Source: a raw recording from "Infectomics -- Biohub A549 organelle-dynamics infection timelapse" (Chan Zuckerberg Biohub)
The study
Live A549 human lung adenocarcinoma cells carrying fluorescent reporters are imaged in 3D over time on a combined label-free and light-sheet microscope, to follow organelles with and without virus. With this marker the archive has 30 fields with Zika virus (MOI 5, five wells) and 6 uninfected fields (one well).

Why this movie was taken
It is one field of that collection, from well B4, Zika virus at MOI 5; it was not chosen for what it shows and may be uneventful. Left panel: fluorescence, green = TOMM20 (mitochondria), magenta = pAL17 (viral infection reporter). From general knowledge, not the record: flavivirus sensors of this kind are anchored in the endoplasmic reticulum and move into the nucleus once the viral protease cuts them. Right panel: label-free phase of the same field, one plane. 61 frames, 30 min apart, from 5 h to 35 h after infection (taking the archive's 'hours post perturbation' as the first frame); virus addition is not filmed. 0.227 µm per pixel. Fluorescence is a projection that may not span the cells' whole depth, shown with gamma 0.7 and fixed contrast; the brightest parts can saturate. Bleaching, drift and focus are uncorrected.

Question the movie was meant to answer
Do the reporter's location and brightness, the mitochondria and the cells' appearance change over these 30 h, and if so when and in which cells?

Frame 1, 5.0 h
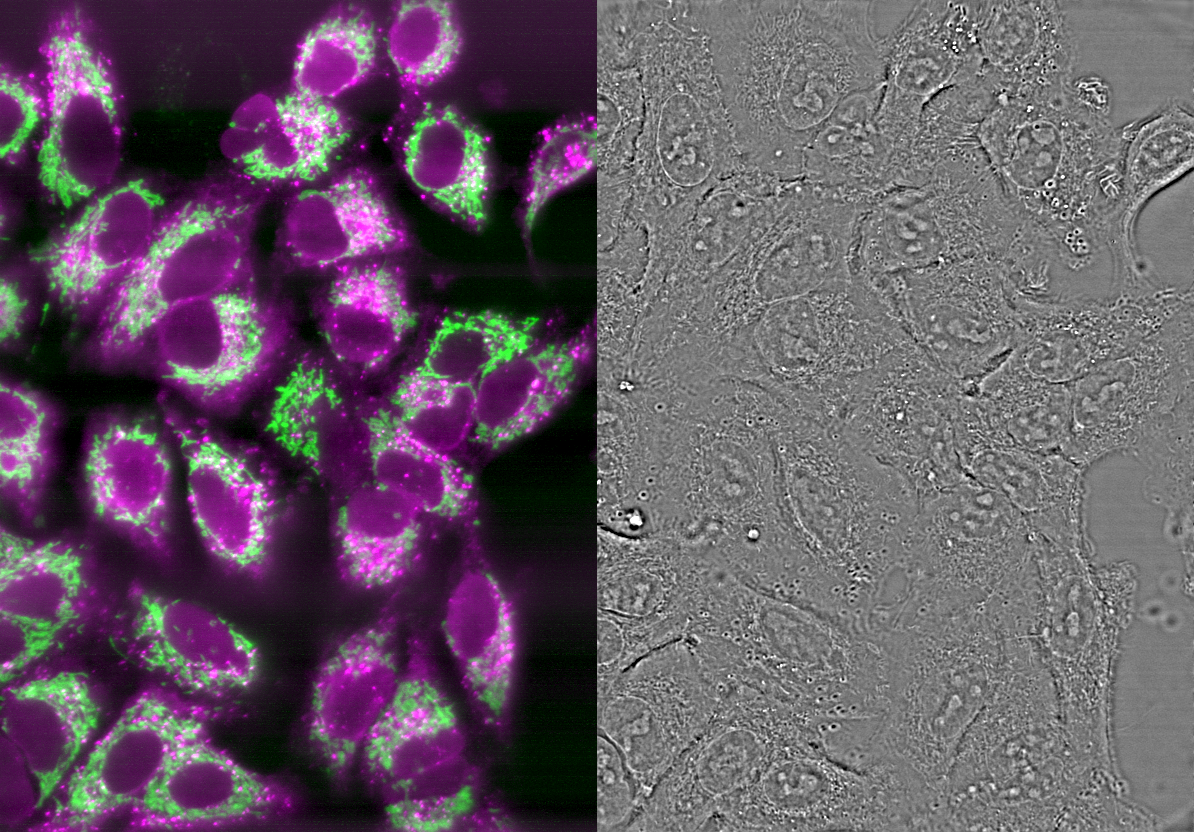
These A549 cells, a lung epithelial line, form a flat, spread layer that still looks healthy 5 h after receiving Zika virus. Zika enters by endocytosis and has its RNA translated at the ER as one polyprotein, which the viral NS2B-NS3 protease helps cut apart; replication then remodels ER membranes close to the mitochondria. The reporter is presumably an ER-anchored protease substrate whose freed fragment enters the nucleus, while TOMM20, in the outer mitochondrial membrane, shows whether the mitochondrial network keeps its shape and position.

Mitochondria are mostly threadlike and branched, gathered around the nucleus and often massed on one side, with no widespread fragmentation. Label-free phase shows attached cells with smooth nuclear outlines and distinct nucleoli; some contain refractile granules, perhaps lipid droplets or vesicles.

The reporter already fills most nuclei, and among the mitochondria it is patchy, with puncta brighter than the nucleus beside them. Uninfected fields of the same experiment start with the same pattern, so nuclear signal alone does not identify infection here. Leaky or incomplete ER anchoring is a likely explanation; the puncta may be lysosomes or aggregates. Expression varies between cells, so each cell's change from its own starting level will be the more telling measure.

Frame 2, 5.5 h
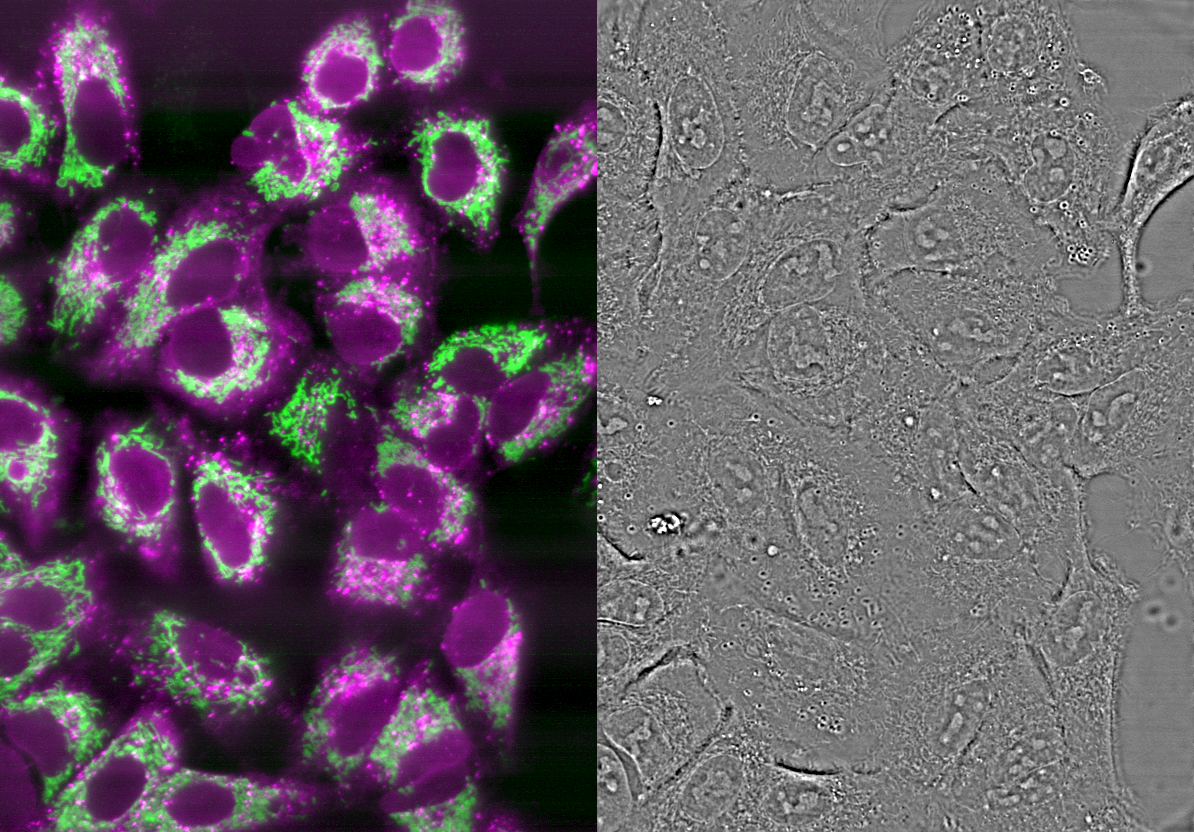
The cells carry on with ordinary housekeeping over this half hour, and nothing in the field marks a step in infection. Their mitochondria remain threadlike and keep to the same side of each nucleus. Individual threads have been rearranged, as expected from routine transport along microtubules, fusion and fission, but no cell's network has collapsed or broken up.

The reporter stays in the nuclei at about its starting level, perhaps slightly dimmer in some, which bleaching or focus could explain. No cell shows the nuclear gain that fresh cleavage should give, so any viral protease is probably still too scarce to add to the existing nuclear pool. The bright puncta have changed position among the mitochondria, so they are probably mobile vesicles such as lysosomes rather than fixed deposits, though a 30 min interval cannot track each one.

Phase shows cells still spread and attached, with intact nuclei and only small shifts of their edges.

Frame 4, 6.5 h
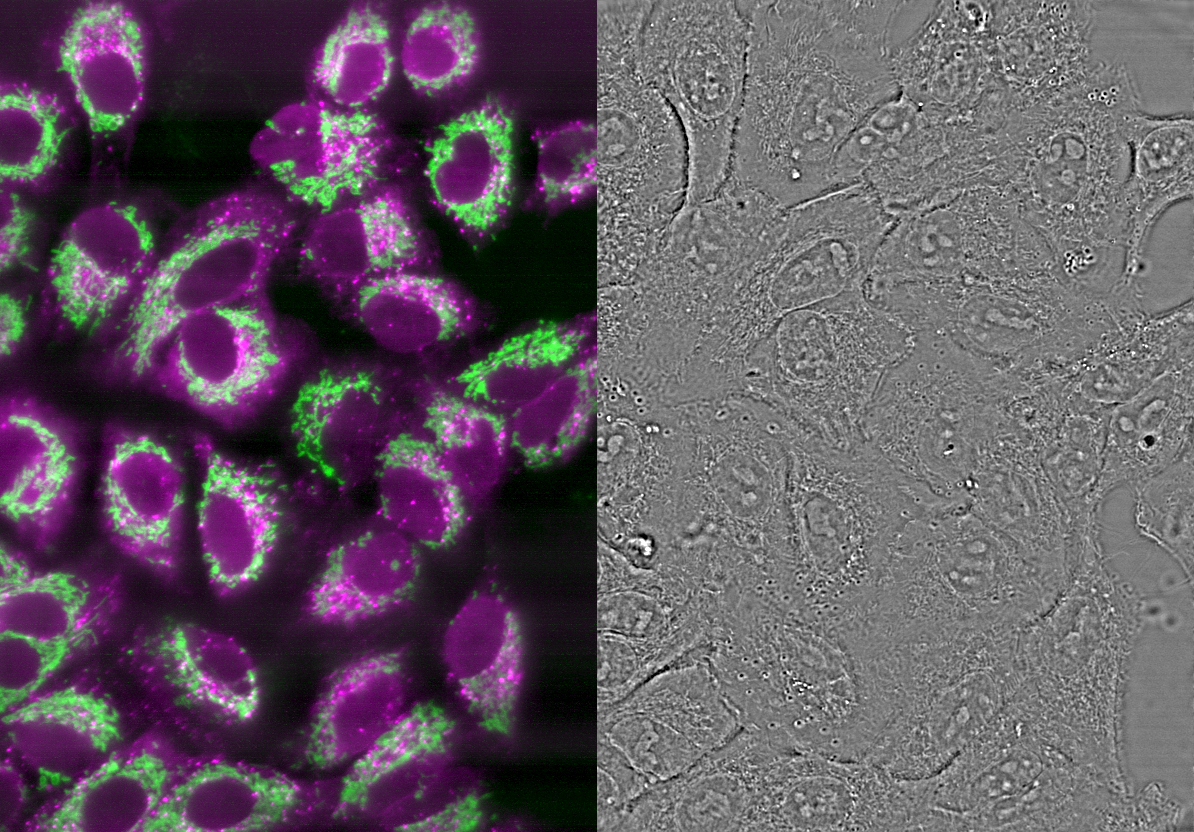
The cells are crawling and reshaping within the layer, and their organelles follow; nothing yet separates infected from uninfected behaviour. The spindle-shaped cell at the gap by the upper right draws its body in and its long reporter-filled tail fades from the fluorescence, while a thin process stays in place in phase. The tail has therefore probably thinned or left the focus, rather than been pulled in. The elongated cell at the upper left becomes more compact as its nucleus moves away from its tapered end, as cells do when they crawl or begin to round for mitosis.

Mitochondria are carried with these movements. In the central cell with little reporter, a patch beside the nucleus opens over the hour into a crescent around it, still made of threads. That probably reflects nuclear movement plus microtubule transport rather than viral damage, since neighbouring networks stay threadlike.

No nucleus gains reporter clearly; several look slightly dimmer, which bleaching or focus could explain. Fresh protease cleavage therefore remains undetected, although this does not exclude early replication.

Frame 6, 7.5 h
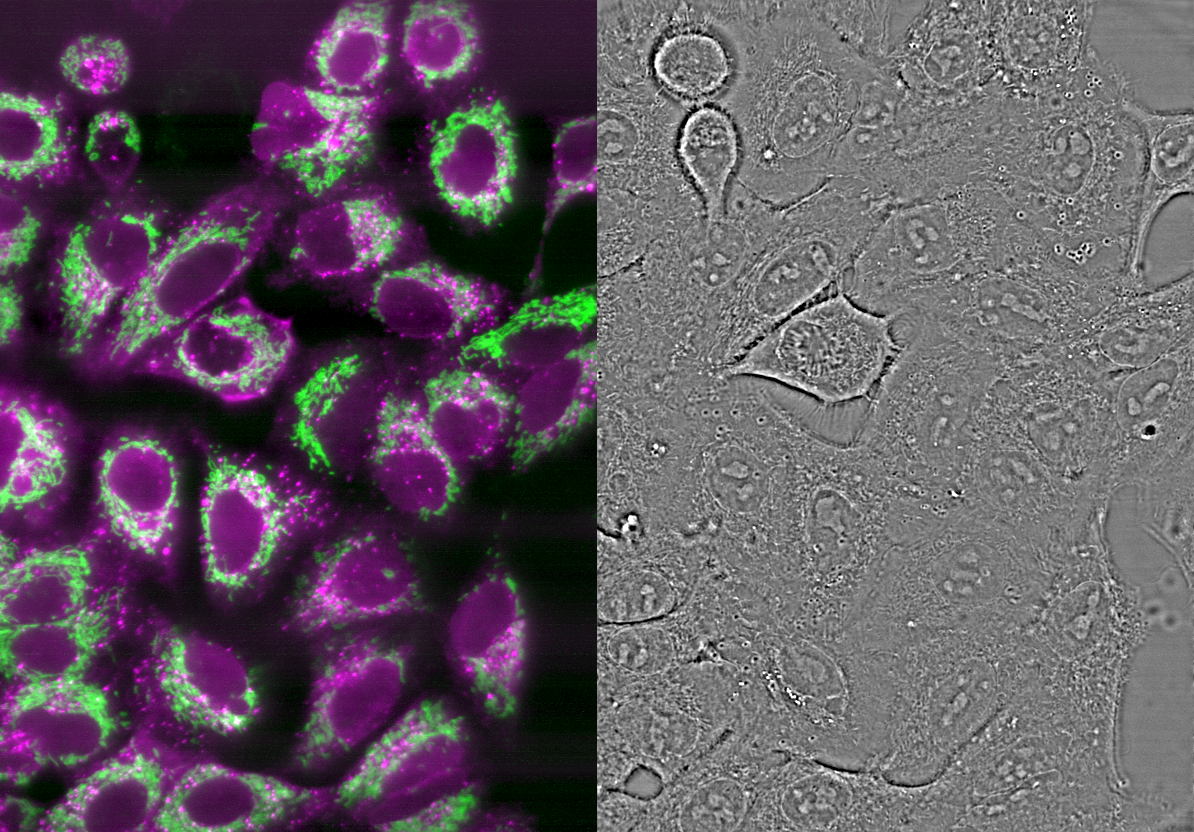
The cell cycle is still running at 7.5 h. The elongated cell at the upper left rounds up, shows a bar resembling a metaphase plate in phase at 7.0 h, and by 7.5 h has become two compact daughters, the lower still tapering into a tail. Its mitochondria disperse and are shared between both daughters.

The central cell probably follows: it pulls in its margins, leaving retraction fibres, and its nuclear texture turns coarse, as in prophase or prometaphase. Its nuclear reporter falls and becomes patchy while the cell edge brightens, as expected if a soluble pool escapes a failing envelope and condensed chromosomes exclude it; cell thickening may add to the edge signal. Such mitotic redistribution must not be read as an infection change.

Elsewhere networks stay threadlike and no interphase nucleus clearly gains reporter. The spindle-shaped cell by the upper-right gap shows its reporter-filled tail again, so that cell had kept its extension. Division does not show that these cells are uninfected.

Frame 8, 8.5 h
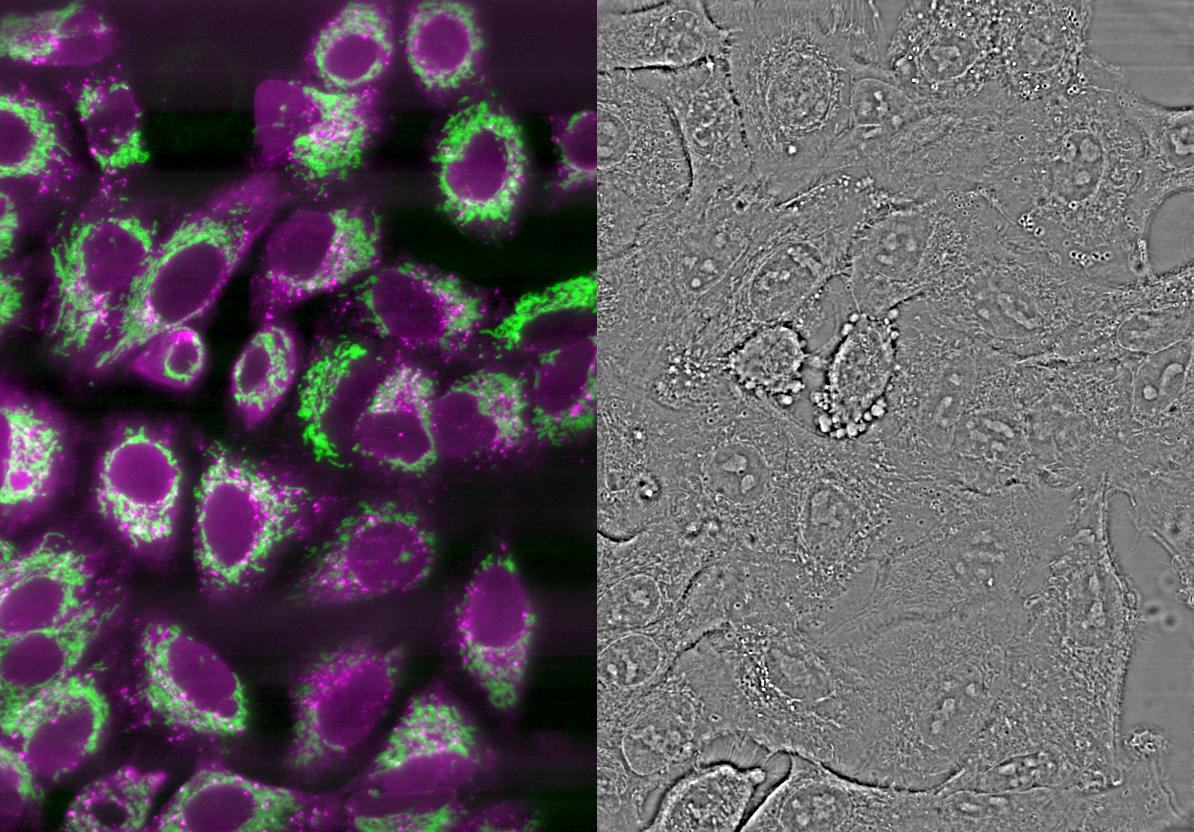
The central cell completes the division anticipated at 7.5 h: it is fully rounded at 8.0 h, with retraction fibres holding its footprint, and by 8.5 h it has become two daughters. Their margins bleb, as is common late in cytokinesis when cortical tension is uneven. Apoptosis is unlikely because each daughter keeps threadlike mitochondria ringing a central nuclear area. The reporter is still stronger in their cytoplasm than in that area, so nuclear re-import is probably incomplete.

The earlier pair is further along. Both daughters flatten and respread, and the upper one again has a reporter-filled nucleus by 8.0 h. That refilling probably reflects nuclear envelope reassembly and import, not new protease cleavage.

A cell at the lower left edge now draws in its margins, its nucleus darkens in the reporter and its texture coarsens, probably marking another entry into mitosis.

Interphase neighbours keep threadlike mitochondria and show no clear nuclear reporter gain, so infection remains undetected.

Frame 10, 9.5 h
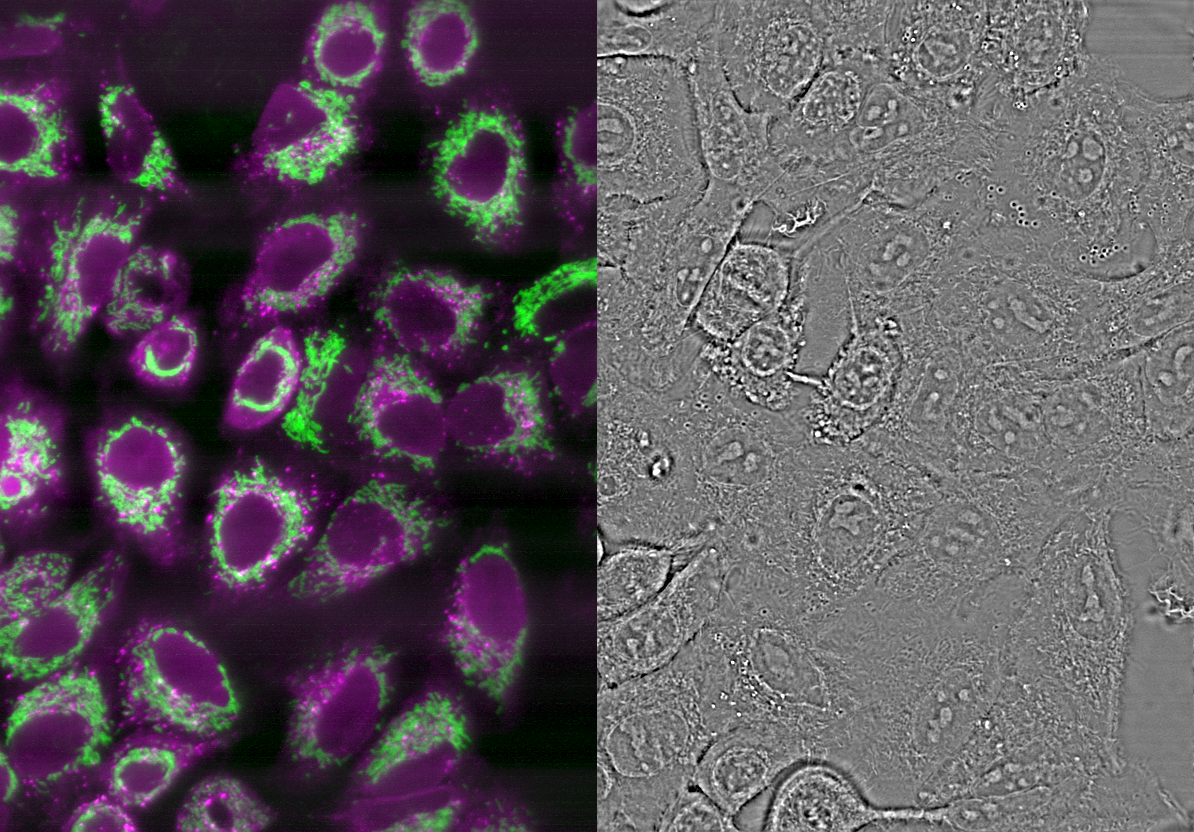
Division spreads through the layer, with several cells at different stages. The spindle-shaped cell beside the left central daughter still has its tail and reporter-filled nucleus at 9.0 h. By 9.5 h it is round, with retraction fibres, a plate-like bar in phase, dispersed mitochondrial threads and no filled nucleus, as in prometaphase or metaphase. A barely labelled cell near the upper left shows a similar bar at 9.0 h and is two daughters by 9.5 h. The lower-left cell has also divided, confirming the mitosis suspected at 8.5 h, and its neighbour has rounded and lost nuclear reporter.

The central daughters bleb less, stay joined by what is probably a midbody bridge, and begin refilling their nuclei with reporter. Their mitochondria tighten into perinuclear rings or crescents. A lower-left daughter has a similar ring, so compact post-mitotic shape and microtubule reorganisation explain it better than viral collapse.

Interphase cells keep threadlike mitochondria and gain no clear nuclear reporter.

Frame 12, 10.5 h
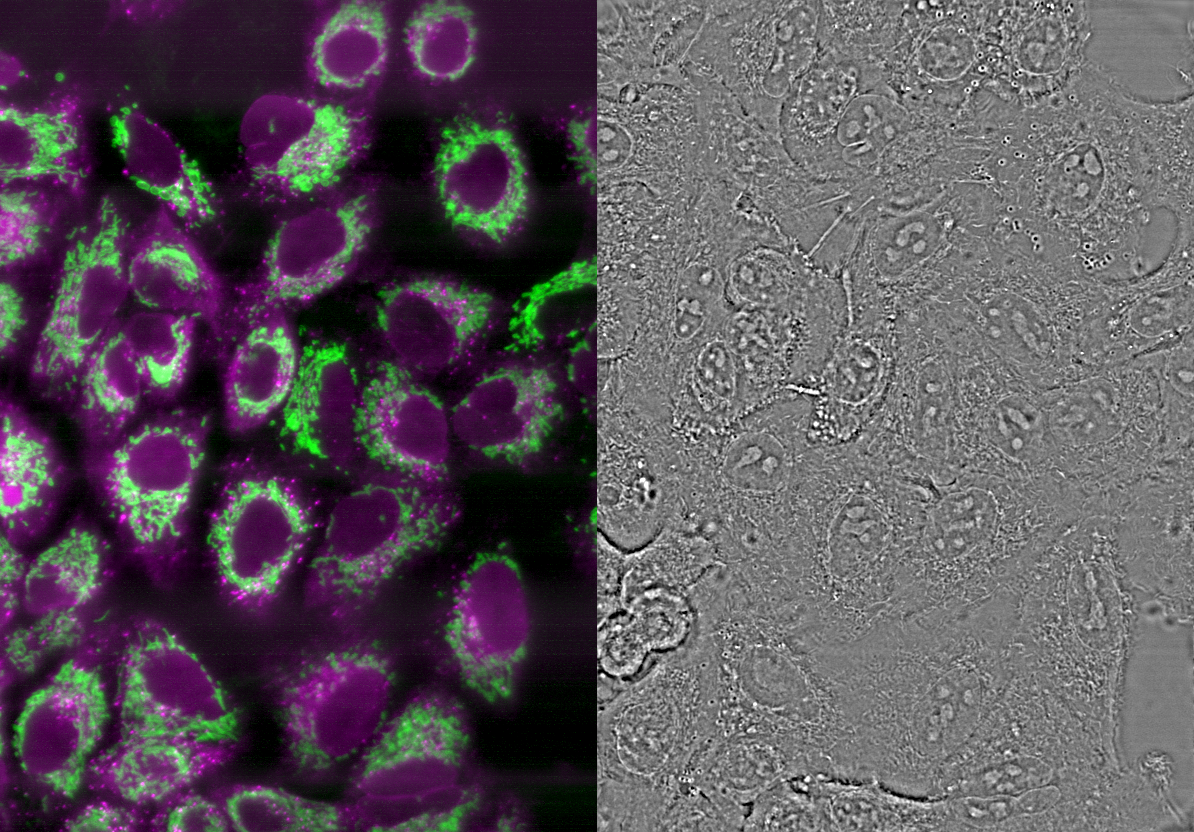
The mitotic wave now moves into exit and respreading. The spindle-shaped cell that rounded at 9.5 h has divided by 10.0 h, its daughters settling on either side of the left central daughter. By 10.5 h both have flattened, with round nuclei visible in phase, and the reporter is concentrating again in the lower daughter's nucleus. The rounded cell at the bottom left has probably divided too. The older central daughters, still joined by their bridge, loosen their mitochondria: the right one's tight ring opens into threads, which supports a post-mitotic rather than viral cause.

At the left edge, another cell or pair contracts and becomes lobed and blebbing. Late division is likely, though early death is possible; threadlike mitochondria remain there.

A mitochondria-rich cell nearby holds a compact, intense reporter body, larger than ordinary puncta. It was already present at 8.0 h and brightens slowly while ordinary puncta fade across the field. It may be a micronucleus or nuclear lobe collecting reporter, an aggregate, a lysosome or virus-altered ER. No interphase nucleus clearly gains reporter.

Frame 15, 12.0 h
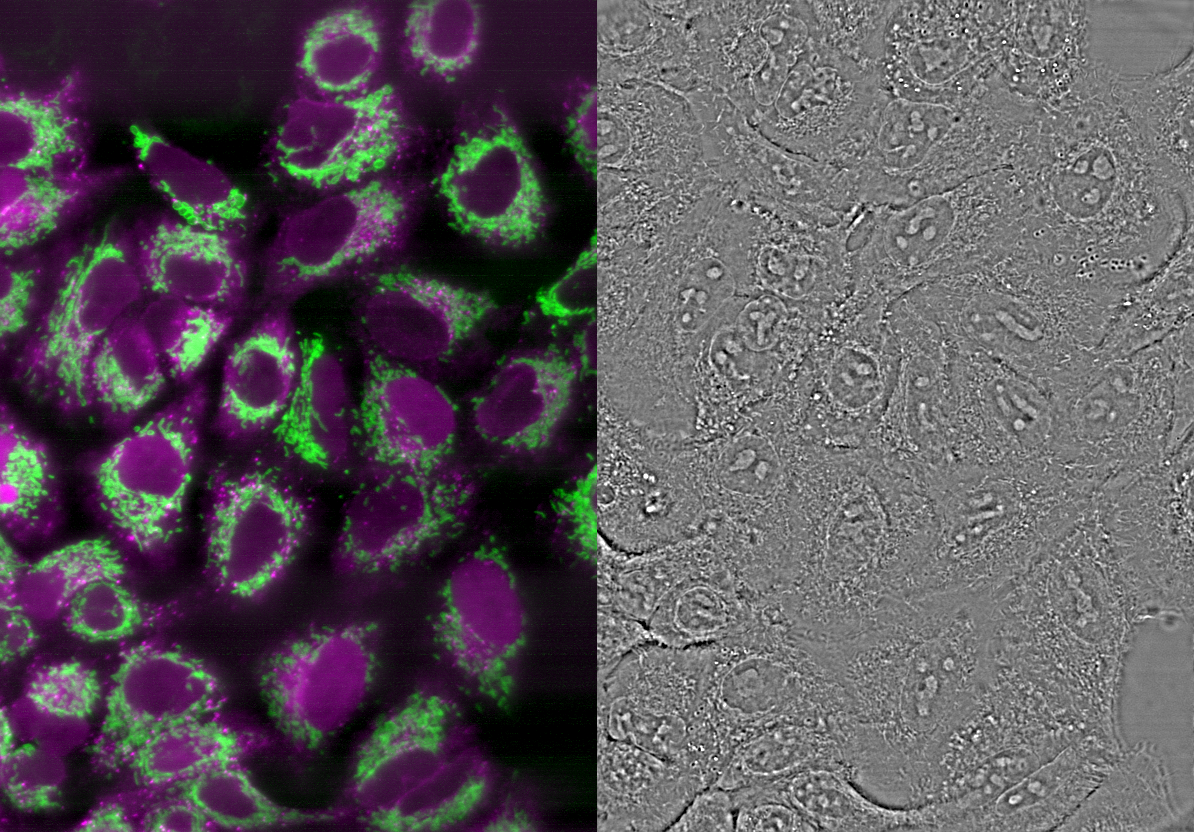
The layer is completing its divisions, and one interphase cell may now show the first selective rise in nuclear reporter. The blebbing left-edge cell or pair settles by 11.0 h and flattens beside a round nucleus ringed by mitochondria, supporting late division rather than death. The bridge between the central daughters thins at 11.0 h and is gone by 11.5 h, probably through abscission. A lower-left cell rounds and has probably divided by 12.0 h.

The nucleus right of centre has gained about half since 9.5 h, while the nucleus above it has lost about a third. Two nuclei in the lower half only hold their level as others fade. None of these has just divided, so protease cleavage is a plausible cause of the gain. With a similar ER-anchored reporter, dengue-infected cells began to gain nuclear signal at about 8 h [PMC9640912].

In the narrow cell near the upper left, the lower daughter of the 7.5 h division, TOMM20 outlines swollen or ring-shaped mitochondria from 11.0 h, and a neighbour's threads become thicker and rounder by 12.0 h. Viral, osmotic or light stress could each cause this. Neither cell gains reporter strongly, so the two changes are not yet linked.

